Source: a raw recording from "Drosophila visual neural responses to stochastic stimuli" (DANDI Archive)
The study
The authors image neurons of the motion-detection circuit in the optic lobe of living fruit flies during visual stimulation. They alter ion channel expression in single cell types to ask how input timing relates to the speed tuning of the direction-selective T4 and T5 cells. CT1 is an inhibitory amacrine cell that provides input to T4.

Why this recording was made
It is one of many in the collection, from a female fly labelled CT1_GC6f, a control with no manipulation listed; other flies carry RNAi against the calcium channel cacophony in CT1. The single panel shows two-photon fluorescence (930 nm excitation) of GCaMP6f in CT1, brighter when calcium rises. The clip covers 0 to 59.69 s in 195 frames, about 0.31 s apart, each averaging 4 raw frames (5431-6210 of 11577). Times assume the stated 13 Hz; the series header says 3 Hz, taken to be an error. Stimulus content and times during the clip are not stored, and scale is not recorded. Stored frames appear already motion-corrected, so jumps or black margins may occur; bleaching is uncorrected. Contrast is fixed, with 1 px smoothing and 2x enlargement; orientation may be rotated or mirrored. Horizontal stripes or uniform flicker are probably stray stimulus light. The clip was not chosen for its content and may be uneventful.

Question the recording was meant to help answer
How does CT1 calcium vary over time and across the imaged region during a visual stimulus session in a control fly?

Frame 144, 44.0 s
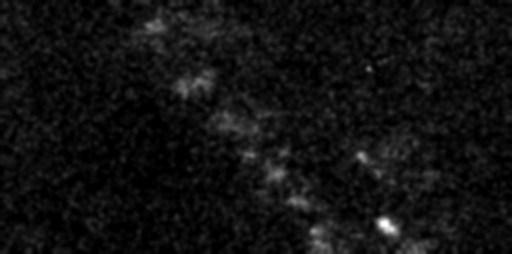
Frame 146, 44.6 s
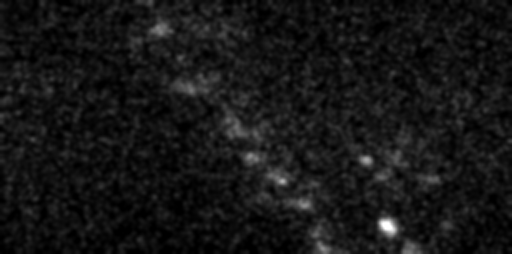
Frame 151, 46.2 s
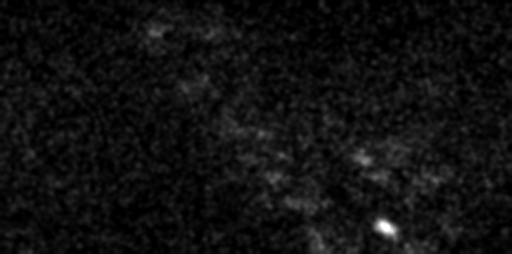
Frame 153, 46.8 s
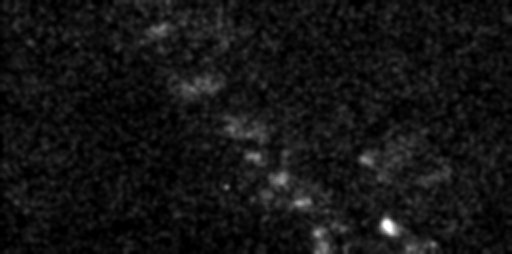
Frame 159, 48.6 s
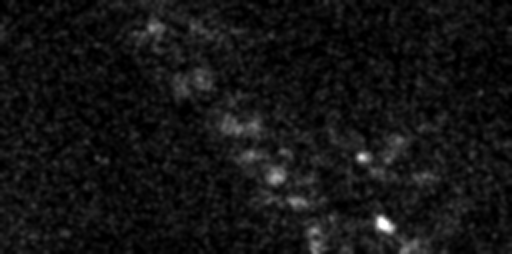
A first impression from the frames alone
Chain-wide dip followed within about a second by a rebound above the usual level. The frames show all parts of the chain fading together by 45.8-46.2 s while the sparse group and its brightest spot persist. The chain is bright again by 46.8 s and above its usual level to 47.7 s (about twice the low, per the notes), then decays. The order dip, overshoot, decay looks like a calcium transient. Possible causes are a stimulus going off then on, rebound after brief inhibition or hyperpolarisation, or a change of behavioural state. CT1 terminals are thought to work as separate units, so a common dip suggests inputs driven together. Tilt of the chain alone is not excluded.

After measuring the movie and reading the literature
Brief shared dip and rebound in CT1 calcium
Once in a minute, seven of nine measured terminals of one inhibitory fly vision neuron dimmed together by roughly a third and brightened about 30 percent above normal a second later, probably in answer to a visual stimulus whose record is missing.

The decisive tests are missing: no stimulus log, no calcium-independent label and no behaviour came with this clip. What follows separates what is seen from its cause.

Seen. CT1 is one cell with a small terminal in each medulla column. In this control fly, 7 of 9 measured regions in a row of terminals dimmed together and then overshot; two faint ones did not do both. The mean fell to 0.60 of its median at 46.2 s and reached 1.23-1.28 at 47.1-47.7 s. There was no order along the row at this frame rate. The sparse group and bright spot stayed within 10% of their medians during the dip. The swing is larger than surrogate traces give (0.3%), but the depth alone is less unusual (2.4%), and single terminals are seldom at their extremes: lowest in 4 of 9, highest in 1 of 9. The overshoot barely exceeds other peaks. Averaging four raw frames could blunt but not create it, and it survives three choices of background.

Motion in the plane does not explain it. A focus change limited to the chain is not excluded.

Cause, inferred. Stray light shows about 5 s flicker alternating with about 5 s quiet. Chain calcium was lower in 6 of 6 flicker epochs than in the interval before, by 10% on average, with or without the event (p = 0.026), while the sparse group and spot were not lower. So the terminals relate to stimulus timing. That makes a response to a broad change of luminance or contrast the likeliest account, and published lobula CT1 recordings show calcium falling and rising with contrast. A wide stimulus would move electrically separate terminals together, so the event says nothing against compartments.

The tie between this event and its presentation is weaker than I first wrote. By eye it lies inside the 44.0-48.9 s epoch, but chance alone gives 27%, and a threshold set from the data puts only 2 of 8 event frames in flicker. I therefore no longer reject 'stimulus off then on', and lower the stimulus account to 65%. Intrinsic rebound alone is weak: of two chain-wide dips, one overshot. Eye movement or state change is untested.

None of 5 other movies shows a clean repeat, although the same event multiplied into them would have been visible; they show other parts of the session and only two are controls. The source paper could not be read. I judge this a probably ordinary visual response, of low interest. The log for raw frames about 6003-6066 would settle it.

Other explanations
1. Axial motion or tilt of the chain (about 10%). For: one plane; spot may be a thick process insensitive to z; correlation of the dip image with the mean falls to 0.75, also expected from lower signal. Against: image shifts ordinary in the dip; spot size and elongation unrelated to chain (r = 0.05, -0.09), though elongation is at the 74-88th percentile at frames 150-151; motion and background terms explain 10% of chain variance and leave residuals of -0.27, -0.31 and +0.23 to +0.27; terminals fade in place. Test that cannot be run: volume or calcium-independent label.
2. Retinal or body movement, or behavioural state (about 13%). For: common to 7 of 9 terminals, once only; such modulation exists in other fly neurons (PMC9651947; PMC10103069 abstract only). Against: no behaviour stored, so untested; no image jump.
3. Intrinsic rebound after hyperpolarisation as the whole cause (about 7%). For: dip then overshoot. Against: 1 of 2 chain-wide dips overshoots.
4. Noise, laser or display (about 5%). For: depth alone p = 0.024 and single terminals unexceptional. Against: spot and sparse group steady; swing p = 0.003.
The first reader's stimulus 'off then on' is not established: by-eye epochs say flicker runs through, data-driven epochs say it weakens. I withdraw my earlier statement that it is wrong.

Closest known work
Nearest opened: PMC8371135 (passages). CT1 terminals in lobula layer 1 with GCaMP6f rise to OFF bars over about 5 degrees, fall to ON bars at the same place, and rise to ON bars in the surround; compartmentalisation is noted. Same: CT1 calcium goes both below and above baseline with contrast. Differs: lobula, local bars, averages; here a presumed medulla chain and one joint dip then overshoot with unknown stimulus. Left as new: only the joint timing in 7 of 9 terminals in one event, which a wide stimulus would also give.
PMC5435463 (opened, passages): CT1 has one terminal per medulla column with inputs from Mi1, Mi9, T4; anatomy only in the passages read.
PMC9651947 (opened, passages): shared gain across visual projection neurons and suppression in saccades; other cells, behaviour measured.
PMC10103069 (not opened, abstract): retinal muscle saccades shift receptive fields.

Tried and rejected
Rejected: in-plane motion, jumps, spot shape and background as predictors (10% of variance); choice of background (event survives all three); duplicated or spliced frames (none); a wave along the chain (no order); the dip in rec_15982453 (motion). Not supported: higher chain variance in epochs (p = 0.13). Came out against my first reading: data-driven epochs leave 6 of 8 event frames outside flicker, and containment in a by-eye epoch has 27% chance.

